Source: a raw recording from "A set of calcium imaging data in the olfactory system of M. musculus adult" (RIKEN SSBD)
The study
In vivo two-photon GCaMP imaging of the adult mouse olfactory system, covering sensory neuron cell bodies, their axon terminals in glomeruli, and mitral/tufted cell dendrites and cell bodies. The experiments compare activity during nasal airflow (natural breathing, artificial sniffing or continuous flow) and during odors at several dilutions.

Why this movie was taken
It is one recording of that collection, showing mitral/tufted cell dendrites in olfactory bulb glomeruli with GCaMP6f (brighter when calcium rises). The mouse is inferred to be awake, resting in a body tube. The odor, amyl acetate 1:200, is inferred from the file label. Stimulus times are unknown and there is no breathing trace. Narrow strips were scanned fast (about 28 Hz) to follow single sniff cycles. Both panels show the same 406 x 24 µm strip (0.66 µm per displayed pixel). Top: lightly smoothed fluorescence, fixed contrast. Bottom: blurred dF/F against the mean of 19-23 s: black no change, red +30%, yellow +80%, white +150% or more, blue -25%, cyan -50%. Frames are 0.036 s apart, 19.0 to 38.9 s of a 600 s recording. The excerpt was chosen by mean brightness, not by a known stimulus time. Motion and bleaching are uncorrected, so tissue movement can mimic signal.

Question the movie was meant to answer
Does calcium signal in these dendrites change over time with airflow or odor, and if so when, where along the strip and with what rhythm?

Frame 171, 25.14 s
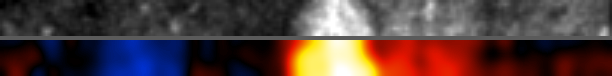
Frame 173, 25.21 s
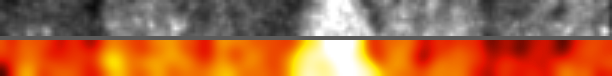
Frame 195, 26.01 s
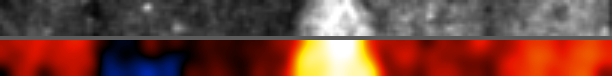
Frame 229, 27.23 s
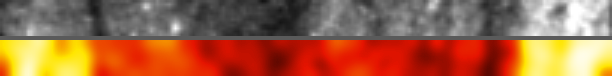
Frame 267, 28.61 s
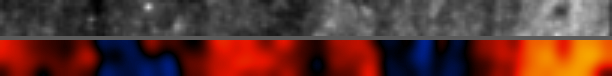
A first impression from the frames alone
Glomeruli that follow the slow early rhythm go largely quiet for about 10 s, then return stronger and faster. Seen: before 25 s the first glomerulus, with its partner more weakly, carries most of the bursting. From about 25.5 to 35.1 s other glomeruli dominate and the first is mostly small or below its mean. From 35.2 s the pair returns, reaching nearly 90% versus about 60% at most before 25 s. Inference: the interval is bracketed like a stimulus epoch. The pair could be airflow-sensitive glomeruli masked by an odor response and released at odor offset, or could respond to a later stimulus or a new sniffing state. This bears directly on the airflow-versus-odor question, but no stimulus time is known.

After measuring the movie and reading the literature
Breathing-linked glomeruli dampened, then surge after likely odor offset
In one stretch of one recording from an awake mouse, two smell-relay clusters keep pulsing but more weakly while neighbours respond to a probable odor, then pulse faster and brighter as that response ends, at the same moment that the image plane shifts, so the size of the surge is uncertain.

Limits first: there is no valve log, breathing trace, clean-air trial or second movie, so stimulus and cause are untested, and everything below is one epoch and 2 of 6 glomeruli.

Mitral/tufted dendrites in a glomerulus share one receptor input, and in an awake mouse many pulse with breathing even without added odor. G1 and its partner G4 appear to do so. The claim was that they fall silent for 10 s while neighbours respond, then return stronger and faster.

The sequence exists, but 'quiet' is wrong. At 25.12 s a third glomerulus jumps by nearly 200% in one frame, and the right-hand one stays high, pulsing, until 35.02 s. G1's pulses at 25.26 and 27.28 s exceed any before. From 27.6 to 35.15 s it still makes 18 pulses, but 16 are below its earlier median; in G4 it is 13 of 16. Its average does not fall, because pulses come more often. Drive per pulse is about 0.6-0.7 of before; the interval reaches 1.04 for G1 without stray-light correction. Image similarity stays near 0.9 to 33 s, so focus did not cause this.

At 35.24 s both step up, to means of 0.87 and 0.54. Median interval is 0.25 s instead of 0.65 s. Pulses above the earlier maximum number 6 of 10 in G1 and 10 of 10 in G4. The fast rhythm is shared with G0, weakly with G3, and not clearly with G2 or G5, partly as a common breathing drive predicts.

Two results count against a simple sniffing account. The focal plane changes in the same 0.25 s bin, and G1's floor rises about 1.37-fold; the surge survives that correction (1.33 vs 0.74) but the gain per pulse does not. And at equally short intervals G1 peaks are 0.34-0.71 in the middle (n=5) but 1.02-1.60 afterwards (n=7), so rate alone fails.

The best account, about 50%, is mixed: odor from about 25.1 to 35.1 s modestly dampens these two glomeruli; near its end a fast-sniffing bout, loss of dampening and a focus shift add up. Active release or rebound as main cause stays at about 25%.

The nearest paper opened, Blauvelt et al. (PMC3610170), reports sniff bursts after odor onset and offset and warns that offset bursts can look like responses. Fast sniffing without odor depolarises putative tufted cells (PMC6030445); suppression is common in awake glomeruli (PMC8059884). What is left as new is one unreplicated sequence. The probable source paper (Iwata 2017) could not be read. The excerpt was selected for its brightness rise and ends soon after the surge.

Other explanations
1. Odor-driven suppression with active release or rebound at offset as the main cause of both phases (about 25%, raised). For: matched-interval peaks do not overlap between middle and post; per-event drive 0.62-0.72; prompt rise as G5 decays; suppression in 21% of awake glomerulus-odor pairs (PMC8059884). Against: first sniffs are larger than any earlier; raw CI reaches 1.04; total drive per second unchanged; the surge lasts about 3 s as fast events; per-event excess over pre vanishes with the new floor; fast sniffs can shrink responses by themselves (PMC6325545).

2. Movement/arousal with a focal-plane shift as the main cause of the rise (about 15%; a likely contributor anyway). For: onset in the same 0.25 s bin; floor up 1.37x; texture changed. Against: deep modulation within the plane; G1 falls to -0.07 (38.5 s bin) and near 0.1 (38.0 s bin) in it; G5 falls meanwhile; event intervals also shorten, which gain cannot do.

3. A later stimulus or unrelated spontaneous sniff bout (about 10%). Only a log or more trials can decide; the coincidence with G5/G0 decay is a single event.

4. Stray light from neighbours: rejected as the cause; the dark gap rises 0.046 to 0.076 in the middle and is 0.052 when G1 is highest.

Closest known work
Nearest opened: PMC3610170 (Blauvelt 2013): M/T glomerular GCaMP in awake head-fixed mice. Same: sniff bursts after odor onset and offset; offset can give apparent responses if sniff bursts occur; sniff bursts without odor change overall activity. Differs: GCaMP2; the passages read do not single out a pair dampened in odor and brighter after. Left as new: only this one dampen-then-surge sequence in 2 glomeruli.

PMC6030445 (opened): fast sniffing without odor depolarises putative tufted and hyperpolarises putative mitral cells. Differs: whole-cell, not an odor-offset sequence.

PMC8059884 (opened): suppression in 21% of awake glomerulus-odor pairs by calcium, 17% by glutamate. Differs: 3-4 s odors; post-offset sequence not seen in the passages read.

PMC11908152 (opened): excited and suppressed M/T glomeruli in one field of awake mice. Differs: concentration series.

PMC3578271 (opened): true OFF responses, verified with three durations. Differs: juxtaglomerular cells.

PMC6325545 (opened): M/T amplitude depends on sniff duration.

PMC13116878 (opened): cites airflow work for glomerulus-specific airflow responses (about 50% of glomeruli in OSN axons, 80% in mitral dendrites).

PMC8127944 (opened): 10 s odor plumes; analysis excludes onset and offset.

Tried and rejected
Silence: rejected; 18 events in the supposed quiet window. Mean below baseline: rejected. Sniff rate as sole cause: rejected by matched intervals. Stray light as cause: rejected. Lateral motion as cause of the fast post-35 s modulation: not supported (|r| up to 0.29), with poor registration in places. Focus change as cause of the mid reduction: rejected to about 33 s. Focus change as contributor after 35.2 s: accepted. 

Could processing or excerpting have produced it? The blur, gamma and 19-23 s baseline alter percentages, not event timing. The excerpt was chosen for its brightness rise, so a striking 25 s step was selected for, and only 2.9 s of surge plus 0.9 s after it are seen; later return to baseline is unknown. Averaging was not involved in the event counts.

Clock dependence: a pooled multi-glomerulus clock gave 1.65, 2.91, 3.10 events/s, so post is barely faster than mid by count (median interval 0.25 vs 0.32 s); the per-event ratios would become about 0.61 mid and 1.55 post. Spectral peaks per epoch were uninformative. One script stopped early; the missing part was rerun in a check.

